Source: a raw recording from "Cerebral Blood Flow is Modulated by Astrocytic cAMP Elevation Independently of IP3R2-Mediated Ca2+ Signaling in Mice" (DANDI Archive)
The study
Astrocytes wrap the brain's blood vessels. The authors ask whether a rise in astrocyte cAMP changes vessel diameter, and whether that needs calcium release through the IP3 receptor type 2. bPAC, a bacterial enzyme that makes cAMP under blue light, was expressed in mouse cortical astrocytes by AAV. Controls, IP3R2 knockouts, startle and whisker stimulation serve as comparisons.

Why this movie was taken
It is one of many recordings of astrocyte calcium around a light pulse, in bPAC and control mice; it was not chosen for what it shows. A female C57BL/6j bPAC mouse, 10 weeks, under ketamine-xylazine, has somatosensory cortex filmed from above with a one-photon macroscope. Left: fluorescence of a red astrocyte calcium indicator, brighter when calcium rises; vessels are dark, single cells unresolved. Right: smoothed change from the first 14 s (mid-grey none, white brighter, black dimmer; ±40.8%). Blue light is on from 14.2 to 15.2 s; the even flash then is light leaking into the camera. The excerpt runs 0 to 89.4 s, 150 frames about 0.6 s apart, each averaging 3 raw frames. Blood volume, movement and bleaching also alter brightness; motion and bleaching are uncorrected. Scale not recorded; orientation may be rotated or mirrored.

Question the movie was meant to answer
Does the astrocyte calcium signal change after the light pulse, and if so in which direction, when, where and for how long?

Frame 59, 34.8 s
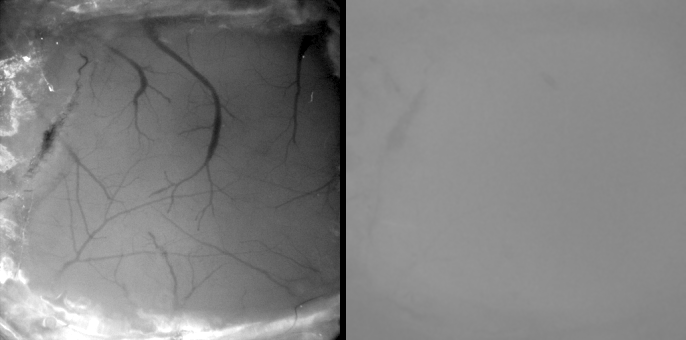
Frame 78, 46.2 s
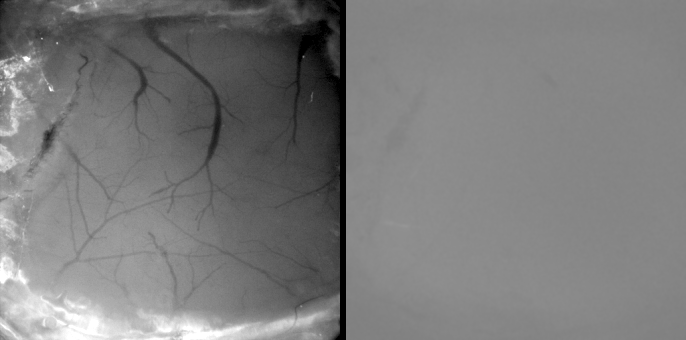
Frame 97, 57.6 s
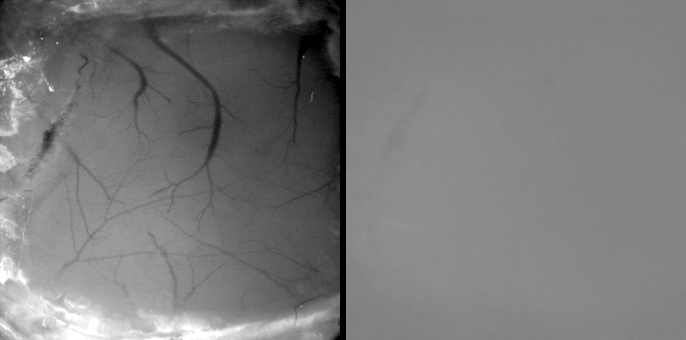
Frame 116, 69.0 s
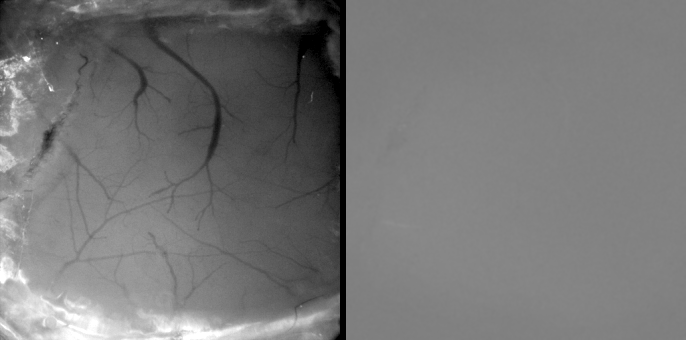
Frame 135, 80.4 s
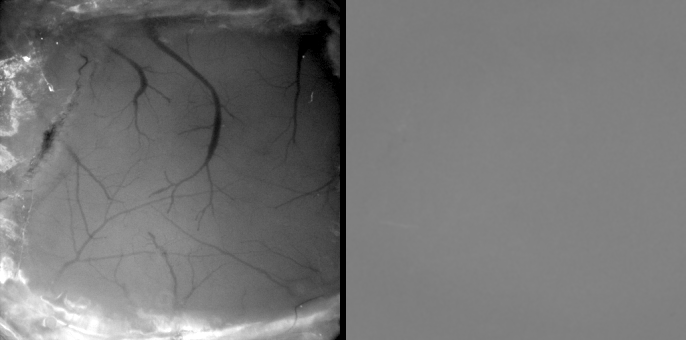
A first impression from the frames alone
The slow tail may hide a sustained calcium plateau once bleaching is allowed for. The uncorrected signal seems to drift home over about a minute: about 6% at 34.8 s, 4% at 46.2 s, 3 to 4% at 57.6 s, 2% at 69.0 s, up to 1% at 80.4 s and 1 to 2% below baseline at 89.4 s. By the notes, the non-responding control loses slightly at 34.8 s, then about 2, 3, 4, more than 5 and 5 to 6%. Subtracting the control leaves roughly 6% from about 35 to 80 s, then 4% or so at the end. The tail could then be a plateau rather than a decay. Astrocytes might stay at a slightly raised calcium set point after one second of light, for example through store-operated entry or altered pump balance, which are guesses. The caution is that the side with the smaller peak ends with a similar or larger corrected residue, and a residue scaled to the first response would not do that. Slower bleaching in this mouse than in the control is therefore a serious alternative.

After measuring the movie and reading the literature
Apparent calcium plateau depends on borrowed bleaching control
After a one-second light pulse the astrocyte signal in this mouse falls steadily back to about its starting level, and it looks like a lasting plateau only if the fading of another mouse is subtracted, fading that this recording did not show before its pulse.

The deciding test, a recording of this mouse without blue light, is not among the movies, so bleaching here is estimated, not measured. A one-second pulse of blue light, which makes cAMP in this mouse's astrocytes, is followed by a large brightening of the calcium indicator and a slow tail. The first reader proposed that the tail is a calcium plateau concealed by bleaching. The values are right: over the cortex the signal is +4.5% at 34.8 s, 0.1% at 80.4 s and -1.3% at 88.8 s, and subtracting the control mouse leaves 6.2, 5.6, 5.6, 5.3, 5.7 and 4.5%.

The control's fading does not appear to belong to this recording. The control faded at -0.075 %/s before its pulse and kept that rate; the bPAC recording drifted at +0.018 +/- 0.014 %/s, between -0.005 and +0.036 with the choice of window, whereas a flat plateau needs about -0.103. Corrected by its own baseline the trace falls to between -0.7 and -4.0% at the end.

Space gives a second test. The late fall is steeper where the response was larger, in 5 of 5 bPAC movies, and remains so when patch brightness is allowed for; simulated brightness-dependent bleaching does not reproduce it. Simulated plateaus on control patches return control-like bleaching of about -0.06 %/s at zero response, against +0.033 (0.003 to 0.059) here. Third, 0 of 4 other bPAC movies is flat after the same subtraction.

Some measurements go the other way. The baseline lasts 14 s. The same mouse drifted down before the pulse in its two other sessions (-0.046 and -0.135 %/s). The zero-response estimate disagrees with that drift in both. Own-baseline correction is uneven: rec_16130117 was flat before its pulse but ends at -5.7%, and rec_16130125 ends at +6.7%. The control-subtracted fit in this movie has a constant of +4.9%. A small residue beyond 90 s is therefore not excluded, and there is one control only.

Processing matters. The clip is 450 of 1,600 raw frames, so longer baseline and tail are not seen. Field averaging contributes: after matched control subtraction the weakly responding third is flat (+0.005 %/s) and the strong third falls (-0.043), so the flat mean is partly a cancellation. Display scaling is not responsible.

What is seen is a declining, response-scaled tail. Whether it is calcium, blood volume or indicator kinetics is untested; widefield fluorescence is known to follow blood volume (PMC12119086), though surface vessels did not widen detectably. The source paper was not found. The plateau is best explained by a borrowed bleaching correction.

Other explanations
(a) True 4-6% calcium plateau hidden by bleaching, about 7%. For: the control-subtracted mean is nearly flat; the same mouse's other two sessions drift down before the pulse. Against: own baseline, tile test, 0 of 4 other movies.
(b) Small residue beyond 90 s on top of a decay, about 10 to 15%, not exclusive. For: own-line corrected, the same mouse's 3 s movie is at +2.1% and rec_16130125 at +6.7% at 88.8 s. Against: both are still falling, main is at -2.8, 9994 at 0, 117 at -5.7%.
(c) Haemodynamic dimming contributing to the late fall, about 25% as a contributor. For: known widefield confound (PMC12119086); end values are lower where the response was larger. Against: four vessel segments change width by no more than about 2% at the end and their shadows get shallower (depth 0.95 to 0.98).
(d) Blue-light photoswitching of the indicator: unlikely as the main cause, as the control is at -0.6% at 16.2 s, assuming the same indicator.
(e) Motion or saturation: not at this scale (saturated pixels and tiles masked).

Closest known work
Nearest opened: PMC12119086 (passages), widefield and two-photon GFP signals in mouse cortex change with blood volume. Same: slow fluorescence change that need not be the indicator's target. Differs: no bPAC, no astrocyte calcium, not about bleaching. Nothing is left as new, since the plateau is not supported. PMC10487464 (passages): Astro-Opto-alpha1AR mice, 3 s blue LED through thinned skull, vessels by macroscope; Gq rather than cAMP, no minute-long calcium plateau in the passages read. PMC12554215 (passages): DdPAC cAMP in cortical astrocytes, blood flow +1.5% in WT (p = 0.07) after 10 min light; no calcium time course in passages read. PMC12440239 (passages): ChR2 astrocytes in slices, detrended Rhod-2 traces, discusses rising calcium baseline with longer stimulation. PMC7875401 (passages): ChR2 astrocyte model, raised basal calcium during light. Not opened, abstract opening only: PMC7068654 (resting astroglial calcium by time-resolved imaging), PMC13167472 (red indicators can photoswitch under blue light).

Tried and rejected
Exponential-plus-constant fits: the own-corrected fit in main is unconstrained (tau 244 s, constant -31%); the control-subtracted fit gives a constant of +4.9%, which favours a plateau but inherits the control's bleaching. Vessel/tissue ratio as a blood-volume readout: drifts +1% in the control and follows the overall signal. Late undershoot as a finding: 2 of 5 bPAC movies clearly below zero after own-line correction (main, 117), the others at 0 or above, and main's value depends on baseline window. Brightness-dependent bleaching as the cause of the tile pattern: tested and not sufficient. No no-light recording available.

